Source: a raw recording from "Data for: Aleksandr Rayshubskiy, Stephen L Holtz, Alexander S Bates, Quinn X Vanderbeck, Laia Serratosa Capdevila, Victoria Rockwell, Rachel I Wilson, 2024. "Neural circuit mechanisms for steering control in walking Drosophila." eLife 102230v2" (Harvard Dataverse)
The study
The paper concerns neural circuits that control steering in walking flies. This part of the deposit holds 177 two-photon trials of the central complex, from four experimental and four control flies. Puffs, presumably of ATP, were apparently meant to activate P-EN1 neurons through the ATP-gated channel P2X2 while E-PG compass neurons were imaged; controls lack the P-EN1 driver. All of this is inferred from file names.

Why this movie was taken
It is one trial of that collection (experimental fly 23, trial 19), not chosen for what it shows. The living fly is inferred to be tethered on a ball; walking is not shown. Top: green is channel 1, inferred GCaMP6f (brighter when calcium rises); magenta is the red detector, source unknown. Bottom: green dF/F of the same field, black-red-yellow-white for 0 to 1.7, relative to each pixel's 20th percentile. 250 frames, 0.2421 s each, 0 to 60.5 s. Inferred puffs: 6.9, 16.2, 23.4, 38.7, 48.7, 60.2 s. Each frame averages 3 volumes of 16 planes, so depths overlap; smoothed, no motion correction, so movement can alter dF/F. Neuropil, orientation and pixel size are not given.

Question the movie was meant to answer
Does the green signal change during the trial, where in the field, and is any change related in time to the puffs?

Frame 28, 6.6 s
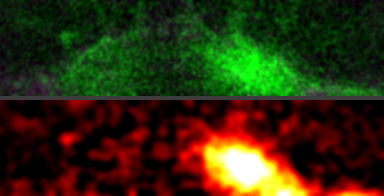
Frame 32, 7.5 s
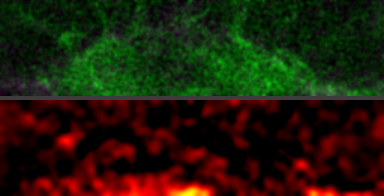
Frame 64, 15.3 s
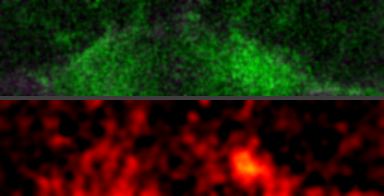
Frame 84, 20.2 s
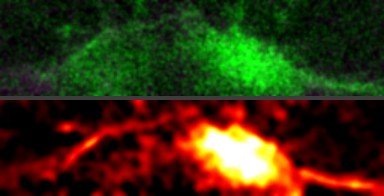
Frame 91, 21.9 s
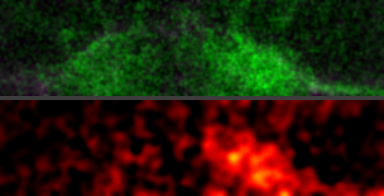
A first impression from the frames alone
The original lobe is active or newly surging shortly before all six puffs. The lobe had fresh or renewed activity just before each inferred puff: saturated at 6.6 s, building from 15.3 to 16.3 s, recovering at 23.3 s, strong at 37.7 s, saturated at 47.9-48.4 s, and flaring at 59.3 s. The puff intervals are irregular (about 9, 7, 15, 10 and 11.5 s). This could mean puffs were triggered by the bump or by behaviour, that an earlier event in the puff protocol excites the fly, or that inferred times are late. If so, the fall after each puff partly reflects the end of a bout. Chance is a serious alternative, since the lobe is often active and also had bouts with no puff after them (1.7, 20.2, 28.7, 31.6, 53.5 s).

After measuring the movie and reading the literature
Puffs sometimes followed flares; they were hand-timed
A patch of activity in the fly's brain compass was strong or building at three of six drug puffs in this trial, no more than chance could give, but in a second trial it flared before three of three puffs, and since the authors say they fired puffs by hand to make the patch jump far, the experimenter's timing is the likeliest reason.

In this trial alone the claim is not established. The compass bump, inferred from driver and anatomy, spends much of the minute on the right of the imaged ring, above 0.2 dF/F for 58% of the time. It was strong at 2 of 6 puffs, building at 1, weakly re-rising at 1, already decayed at 1 and at baseline at 1. Against windows clear of earlier puffs, the pre-puff second is not unusual (P 0.13; 4 of 6 above the median), and 5 of 11 bouts had no puff near them. Six puffs give a weak test.

A corrected test in other movies changes the picture. My first zone missed a lobe that is plainly visible in the maps. With a lobe ROI, fly17_trial20 shows a fresh left-side flare before 3 of 3 puffs (0.82-1.01 against 0.14, P<0.001), after which activity jumps to the right. fly17_trial18 and fly19_trial01 are not significant, nor are the two controls. Pooled, 13 of 19 experimental puffs exceed the median clean window (P 0.006; leave-one-out 14 of 19, P 0.009), against 7 of 17 in controls. Without fly17_trial20 it is 10 of 16, P 0.07.

What is robust is the response: a repeatable landing pattern in 4 of 4 experimental movies and 0 of 2 controls, half-rising 0.26-0.61 s after the logged pulse. The times are therefore not late.

The authors write that the bump tended to jump to the same place and that they timed each injection by hand to maximise the jump. Firing when the bump sits away from its landing site would put activity in the original lobe first. Spacing is nearly regular in control 04 (5.7-6.6 s) and looser in experimental flies (7.2-16.8 s), which fits; control 03 has one 13.3 s gap and the same overall spread as fly 23 (CV 0.29 and 0.28), which does not discriminate. Clean-window avoidance of the landing site is also not significant. So the bump-triggered idea is right in kind, through a human hand, but its part in this trial is inferred; walking and operator records were unavailable.

Could processing have made it? Each frame averages three volumes over 0.24 s, so timing may smear by about a frame, less than the roughly one-second lead seen in fly17_trial20. Overlapping depths and the clipped lower edge hide part of the ring, so 'inactive' may mean the bump is out of view. Per-pixel baselines affect size, not timing. The excerpt is 6 of 177 trials; no wider claim is made.

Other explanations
Chance from the high base rate, in this movie: 0.30. For: P 0.11-0.13, 5 of 11 bouts without a puff, weak activity at 3 of 6 puffs. Against: hand timing stated by the authors and 3 of 3 in fly17_trial20.
Coupling through behaviour (walking or turning raises the bump and prompts the operator): 0.05; untestable here, a variant of manual timing.
Late logged times: 0.02. Against: landing half-rise comes 0.26-0.61 s after the pulse at 18 of 18 testable experimental puffs; in fly17_trial20 the start-lobe flare and the puff response are at different sites.
Protocol cue exciting the fly: 0.02. Against: one pressure pulse, manual trigger; no pre-puff rise in 0 of 2 control movies, although control 03 is dim and shows no clear bump.
Motion or projection artefact: 0.01. Shift tracks the lobe at most weakly (r 0.31).

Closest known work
PMC12279373 (opened): nearest; same dataset, states bump-dependent manual timing, a fixed landing site and rare control jumps. Left over: only the size of the pre-puff association in a few trials, a consequence of the stated method rather than a biological finding.
PMC10881397 (opened at passages): P2X2/ATP in PFL2 cells by iontophoresis in the bridge; different cells; no pre-stimulus bump result in the passages read.
PMC10881393 (opened at passages): optogenetic stimulation in the steering circuit; not a match.
PMC5440168 (abstract only): angular velocity integration by neurons connected to the compass neurons.
Green et al. 2019 (not opened; not found; known only as cited in PMC12279373): source of the PEN1 ATP procedure.

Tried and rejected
My first cross-movie test ('non-landing lobe') used a zone chosen by variability. It returned 0.19-0.27 in fly17_trial20 although the pre-puff map shows a bright left lobe, so it failed to find a case that can be seen. I dropped it and replaced it with fixed lobe ROIs and leave-one-out zones (a check stopped midway on a code error and was rerun). My earlier statement that the lobe effect repeated in none of the other movies was wrong.
Circular-shift P values near 0.05 and the landing-avoidance P 0.028 are not relied on: the null contains post-puff windows, and clean windows gave 0.11-0.17.
The pooled Fisher P 0.0003 depends on one movie with 3 puffs; without it 0.17.
No-puff movies were not opened (five-movie limit).

